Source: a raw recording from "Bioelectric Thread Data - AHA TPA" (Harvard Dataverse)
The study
Bioelectric threads are fibrin threads seeded with human iPSC-derived cardiomyocytes (WTC-GCaMP6f line), meant to carry excitation between pieces of heart tissue. Here threads were stitched as sutures into an isolated, Langendorff-perfused healthy rat heart; one heart received three sutures in turn.

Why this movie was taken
It is one of several repeated trials, unpaced and paced, with suture 2 in place, collected to test delivering threads by suturing. The view is of the left ventricle. Left: raw fluorescence, grey (inferred green camera; gamma 0.7). Right: dF/F, 0-33.6%, square-root scale, black-purple-orange-pale yellow, against a running 4 s resting baseline, lightly smoothed and damped in dim areas. The channel mixes GCaMP6f calcium (human cells only) with a weak di-4-ANEPPS voltage signal from the rat heart (1-2%, brightening on depolarisation). No stimuli are on the trigger channel. 546 frames of 30 ms, each averaged from 2 ms frames, cover the whole recording, 0-16.38 s. About 33 µm per pixel before 3x enlargement (last logged field). Motion is not corrected, so flicker at edges and texture may be movement; glow beside tissue may be scattered light. Use of a contraction blocker is not recorded. No label marks the suture.

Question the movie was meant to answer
Without recorded pacing, does fluorescence change in the field, where and with what timing, and how much could be movement?

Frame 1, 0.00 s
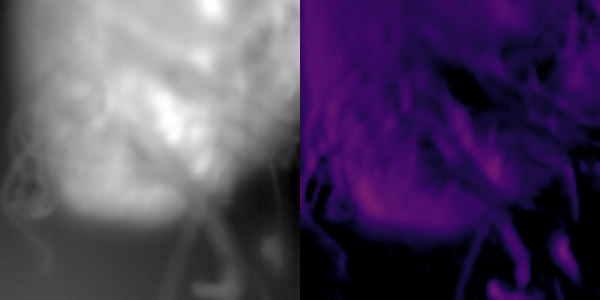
The rat left ventricle is a sheet of electrically coupled muscle, kept alive by perfusing its coronary arteries. Normally each beat spreads from cell to cell through gap junctions: sodium channels depolarise the membrane, calcium enters and triggers further release from the sarcoplasmic reticulum, and the fibres shorten. Into this wall the experimenters have stitched a fibrin thread carrying human iPSC-derived cardiomyocytes. These cells can beat spontaneously, and only they contain GCaMP6f, so a strong, localised calcium rise would point to the graft, while host depolarisation should add only 1-2% through di-4-ANEPPS. With no recorded pacing, the test is whether either population fires, and whether their timing is related.

At this moment the ventricle sits modestly above its resting baseline, by probably a few percent given the square-root scale. The rise is broad across the muscle and strongest along the rounded lower margin and beside a bright ridge, with no compact source that would identify the human cells. Fine strands hang below and loop beside the tissue, but which, if any, is the seeded suture is unknown. Host depolarisation could contribute, but the strands also show elevated signal, as do tissue edges, so displacement during contraction is at least as likely. One frame cannot separate them or establish a rhythm.

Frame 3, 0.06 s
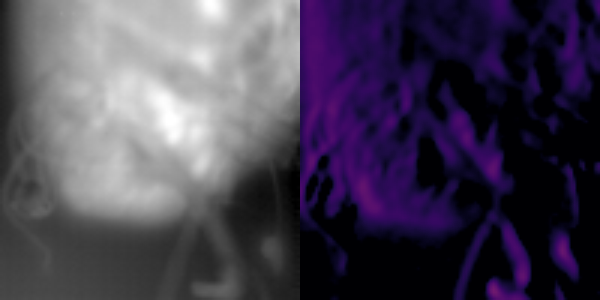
The ventricular wall is probably repolarising at the end of a beat that began before the recording. Over 60 ms the broad elevation drains out of the muscle. It goes first from the wall beyond the bright ridge, which is largely at baseline by 0.03 s, and then thins across the lower wall, lingering along the rounded margin. Rat ventricular action potentials are short, typically tens of milliseconds, because strong outward potassium currents restore the resting potential quickly, so this pace suits di-4-ANEPPS reporting host voltage. Calcium transients in iPSC-derived cardiomyocytes usually decay over hundreds of milliseconds, making GCaMP6f an unlikely source of the broad fall.

The strands below the heart and the ridge fade much less. In the non-muscle strands, that persistence points to displacement, with the relaxing wall perhaps not yet back at its resting position. The ridge could be the same, or slower graft calcium. The raw anatomy barely shifts, yet motion could still shape the uneven fade, so its order is not proof of a repolarisation wave.

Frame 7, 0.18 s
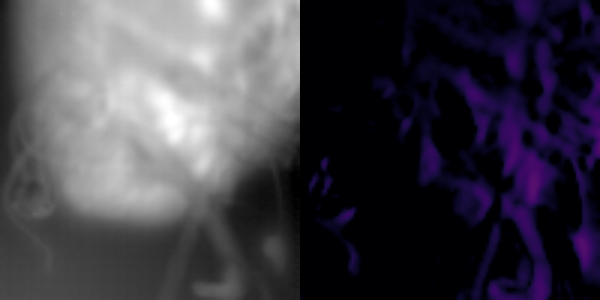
The heart is probably recoiling after its beat, swinging back through its resting position and carrying the attached strands with it. The broad elevation keeps draining from the ventricular wall and is nearly gone from the lower wall by 0.15 s, but a different pattern replaces it. The groove beside the ridge, previously at or below baseline, brightens, as does the wall on the ridge's far side. In the strands hanging below, signal moves from one edge to the opposite edge, with both edges briefly marked at 0.15 s. Heart, strands and a loose object in the bath all shift the same way, by about 15–20 µm since 0.06 s. So small a displacement explains such paired reversals, and it needs no new excitation.

The displacement does not replace the repolarisation reading: the upper wall, with little texture to move, also lost its signal within about 0.1 s. Host voltage probably gave the broad early fall, and movement the pattern that follows it; whether that movement is late contraction or relaxation is open.

The ridge signal also fades as its neighbour rises, so slow graft calcium there now looks less likely. No compact, stationary transient yet points to active human cells, although movement could hide a weak one.

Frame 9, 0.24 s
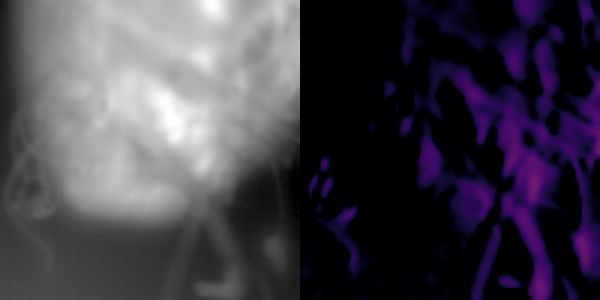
The heart is probably still relaxing and refilling, with the wall easing slowly in one direction and drawing the attached strands along. The elevations already present at 0.18 s strengthen gradually in place over 60 ms: in the wall beyond the ridge, in a widening patch of the lower wall beside the strand junction, and along the same sides of the hanging strands. A host action potential normally crosses a rat ventricle within 10-20 ms and would lift the muscle broadly, yet much of the lower wall stays at or below baseline, so no new beat is evident.

The strongest spot in the wall lies just above the strand junction and stays put as it brightens, at a pace that would also suit slow GCaMP6f calcium in human cells. However, an object hanging clear of the heart brightens about as much over the same interval, so shared displacement remains the simpler explanation. A graft transient there is possible but unproven.

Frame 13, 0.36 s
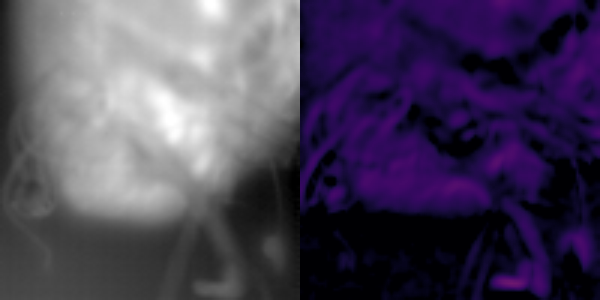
The rat ventricle has probably fired a new beat. From 0.24 to 0.30 s the wall was nearly steady, as expected in diastole; at 0.33 s faint arcs appear in the upper and lateral wall, and by 0.36 s nearly all the muscle has risen together, by about 1% in the upper wall and 2% in the lower, down to a sharp lower margin. The bath beneath stays at baseline, so this is not a lamp change. A rise this broad within about 30 ms suits sodium-channel depolarisation spreading through gap junctions and reported by di-4-ANEPPS. Sampling is too coarse to give direction, and the arcs could be early movement.

The pattern resembles the opening frame, which was then probably the previous beat. With no recorded pacing, the likely driver is the heart's own pacemaker, at a cycle near 0.36 s.

Movement is mixed in: streaks mark the lateral wall, and the hanging strands and hooked object change too. The spot above the strand junction shows no distinct surge that would indicate graft calcium.

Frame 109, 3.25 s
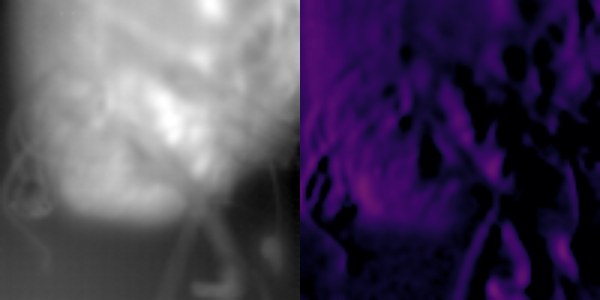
The rat heart keeps firing regularly, about every 0.355 s, while the whole preparation also rocks at nearly the same rate. Brief rises across the muscle come at 2.86–2.89 s and again at 3.22 s, climbing about 2% in the lower wall within 30 ms and fading within about 0.1 s, as host depolarisation and repolarisation should. They have recurred this way since 0.36 s, and none has a recorded stimulus.

The rocking is separate in form. The lateral wall and the ridge down to the strand junction stay raised after each rise, fade to near baseline, and give way to the wall beyond the ridge and the lower margin, before the first pattern returns. The hanging strands switch edges in step, swinging roughly 25–30 µm, which displacement explains and host voltage does not. Contraction could drive this, but a perfusion pulse near the heart rate is also possible.

About 170 beats per minute is slow for an isolated rat heart, where control rates near 310 have been reported (PMC3953749); cooling or surgery could explain it.

The ridge tip brightens with the strands, and no strand or groove carries a strong calcium rise, so the human cells have shown no firing so far.

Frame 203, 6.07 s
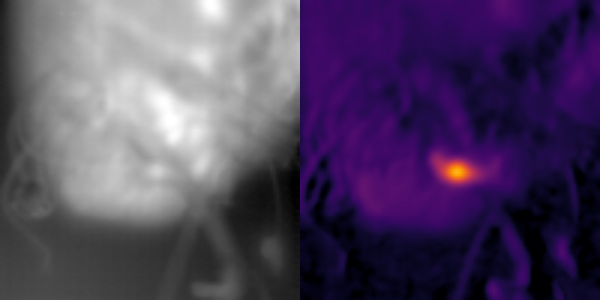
Human cardiomyocytes in the suture have probably fired. A compact signal appears by 5.95 s in the groove between the ridge and lower wall, where the muscle was near baseline. It climbs steadily in place for over 100 ms to about 24% at its brightest point, far above the host dye's range and visible in raw fluorescence. It holds its position as the strands change phase, so movement is unlikely. The slow climb suits GCaMP6f binding released calcium. Extensions toward the ridge and the strand junction by 6.07 s suggest excitation passing between graft cells, or later-firing cells.

The host muscle rises broadly only between 6.01 and 6.07 s, about 0.1 s after the graft began, so that beat did not trigger the graft. The preceding host rise, at 5.71 s, came 0.24 s before the graft signal, a long delay for direct coupling, and the many earlier host beats brought no graft transient at all. The host interval stays near 0.36 s. The graft therefore probably fired spontaneously without capturing the heart.

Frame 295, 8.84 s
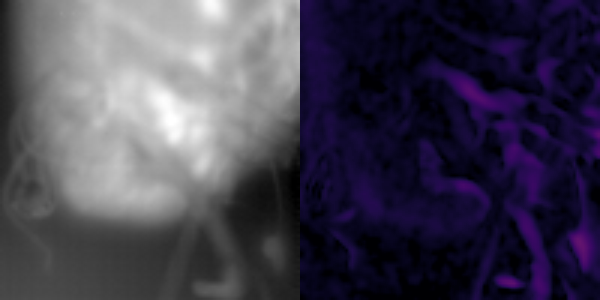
The human cells have carried their excitation out along the thread and returned to resting calcium, while the rat heart kept beating without them. From the groove, where calcium peaked near 6.2 s, the GCaMP6f rise passed the strand junction and ran down one hanging strand to its hooked end, reaching half-maximum there at about 6.3 s and peaking near 6.5 s. That strand and hook are therefore the seeded thread; the other hanging strand stayed dark. The wave took over 0.2 s to leave the groove, then crossed the hanging millimetre in well under 0.1 s. Poor coupling or a hidden path at the wall could cause that delay. By about 7.2 s calcium had been cleared along the whole thread.

Host rises continued every 0.35–0.36 s throughout, unshifted by the graft. At 8.48–8.57 s the lower wall, then more of the upper wall, brightens and falls back by 8.66 s while the strands hold almost constant signal, so displacement alone explains it poorly; no graft response follows.

Between about 7.9 and 8.4 s the heart, strands and a loose object all shifted together by roughly 15–20 µm. This explains why the same edges, including a bent contour bordering the groove, now stay elevated, so that contour is not graft firing. A shared shift points to the preparation, perhaps perfusion, more than to contraction of the graft.

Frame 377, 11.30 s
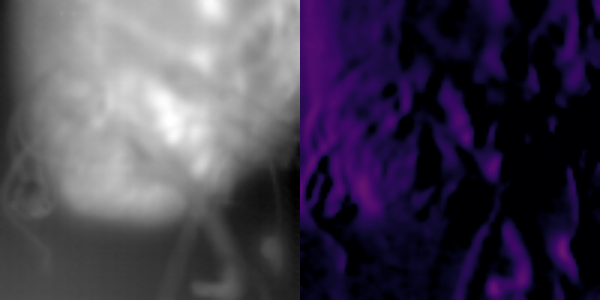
The human thread has fired a second time, while the rat heart beats on at its own 0.355 s rhythm. Calcium rose again in the same groove from about 9.59 s, ran past the strand junction and down the hanging thread by 9.9 s, reached the hooked end by about 9.94 s, and was almost cleared by 11.0 s. Origin, route and delay match the first firing, about 3.6 s earlier, so the groove is probably the thread's pacemaker site here. This onset came about 0.03 s before the host peak at 9.62 s, whereas the first came about 0.12 s before one, so the two tissues hold no fixed phase. Neither the host interval nor its rise changed visibly. Engineered human heart tissue freshly implanted in rabbit hearts behaved similarly, mostly beating independently with a drifting delay, though sometimes entrained for short runs (PMC12477673).

At 11.03 s nearly all the muscle brightens down to a sharp lower margin before the lateral streaks and strand edges change, as host depolarisation should. By 11.12 s the lateral wall falls below baseline and the groove and the wall beyond the ridge rise. Contraction could produce this, but the same reversal followed the host rise by about 0.24 s near 9 s and only 0.12 s now. A changing delay is unexpected if each beat alone drives the movement, so perfusion pulses remain possible. The groove's few percent here keep step with that movement and are not a third firing.

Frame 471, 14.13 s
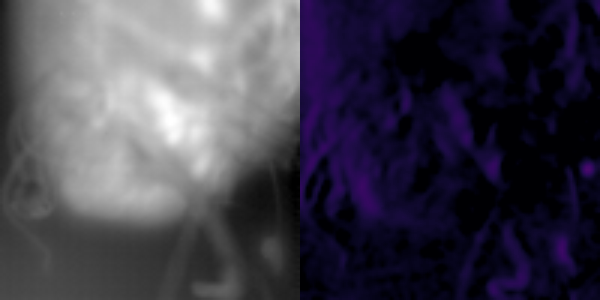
The rat heart keeps the same 0.355 s rhythm, and its electrical signal is again distinct from movement. The wall barely changes from 13.77 to 13.83 s; by 13.86 s the muscle brightens broadly, most in the lower wall, while the bath and hanging strands change little. The rise persists at 13.89 s, in keeping with host depolarisation reported by di-4-ANEPPS. By 13.95 s the wall has shifted: its lateral side falls below baseline and the groove rises, before that pattern fades and reverses by 14.13 s. This displacement hides the exact end of repolarisation. Contraction may contribute, but the displacement does not keep one delay: it peaked about 0.12 s after the host rise until 12.2 s, nearly 0.3 s after it around 13 s, and about 0.1 s after it now.

At the same phase of the beat, the diastolic displacement pattern is weaker than at 11.30 s. Either the heart rests nearer its reference position or the running baseline has caught up, so weaker contraction cannot be inferred.

Neither the groove nor the hanging thread shows a new graft transient. A compact signal beside the heart stays nearly constant throughout the beat and lies over the dark bath, so it is probably a drifting fragment, not firing human cells.

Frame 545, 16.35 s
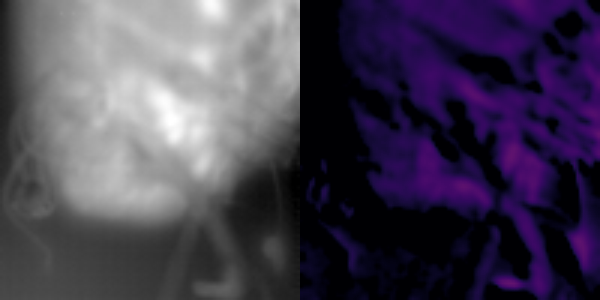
The rat heart is still beating on its own at the end of the recording, with broad muscle rises at 15.99 and 16.35 s, again about 0.36 s apart. The timing of its movement has changed, however. The first rise drains by 16.05 s into the lateral-wall and ridge pattern, and the groove and the wall beyond the ridge take over only at about 16.23 s. They hold that pattern when the next rise arrives. At 11.30 and 14.13 s this reversal came within about 0.1 s of the rise.

Contraction triggered by each beat should follow at a nearly fixed delay, so some of the rocking is probably a separate influence, perhaps perfusion pulses. From 16.0 s the heart, strands and loose object also shift together by roughly 10–15 µm, much as they did near 8 s. That common shift, about 8 s after the last, adds to the late reversal and favours a slow disturbance of the preparation over a change in the heartbeat.

The groove brightens only a few percent, first with the strands and then with the whole muscle, and the hanging thread does not light up, so the human cells show no new transient. They have been silent since the firing that began near 9.6 s, longer than the 3.6 s between their two firings.

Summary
The rat ventricle is a coupled muscle sheet whose voltage is reported weakly by di-4-ANEPPS. The suture's human cardiomyocytes report calcium strongly through GCaMP6f. Without recorded pacing, the ventricle showed broad, brief rises every 0.355 s (about 169 per minute) for the whole recording, roughly 1% in the upper wall and 2% in the lower. They are probably spontaneous host beats, mixed with rhythmic movement.

The human thread fired twice. Calcium rose in the groove between the ridge and lower wall at about 5.95 and 9.59 s, then ran past the strand junction and down one hanging strand to its hooked end, which reached half-maximum at about 6.30 and 9.94 s. That strand and hook therefore carry the graft. Each transient cleared within roughly 1.0–1.4 s of its onset. The other 40 or more host beats brought no graft firing, and neither firing shifted the host rhythm.

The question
The movie largely answers it. Fluorescence clearly changes without recorded pacing. The strongest change travels along the thread, twice, 3.6 s apart, in the same order. Its size, fixed route and slow decay make movement a poor explanation, although without a label its human origin is inferred. The other hanging strand stays dark. Weaker rises recur across the ventricle every 0.355 s. The sharp, broad phase is probably host voltage, best seen at 8.48–8.57 and 11.03 s, when the strands barely change. Much of the remaining pattern, including paired edges, strand reversals and lateral-wall streaks at 0.24 and 3.25 s, is movement of less than about 40 µm. The movie cannot show the direction of host spread or exclude occasional coupling.

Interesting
First, graft and host look independent. The graft began about 0.12 s before a host peak the first time and about 0.03 s before one the second, some ten and a quarter host cycles apart. Freshly implanted engineered heart tissue in rabbit hearts fired at about 0.34 Hz, mostly unentrained, without detectable gap junctions (PMC12477673). With two events my confidence is moderate; longer recordings with an ECG would test it.

Second, the wave needs over 0.2 s to leave the groove, an apparent 2.5 mm/s, but then covers the hanging millimetre at 15 mm/s or more, with frame time limiting accuracy. Both are below the 114 mm/s reported for human monolayers paced at 0.5 Hz (PMC7844414). A weak or hidden stretch where the thread meets the wall could cause the delay; imaging its depth would test this. In one unpaced and one paced repeat of this suture, the single firing began in the hanging thread near the junction and reached the groove about 0.1 s later, so the pacemaker site probably moves.

Third, movement slips against the host rise, following by about 0.24 s near 9 s, 0.12 s near 11 s and 0.3 s near 13 and 16 s. The heart, strands and a loose object also shift together near 8 and 16 s. Similar shifts recur about 8 s apart in the repeats, so perfusion or bath is a likelier cause than graft contraction. I have high confidence in the shifts and low confidence in their source; perfusion pressure and a contraction blocker would decide.

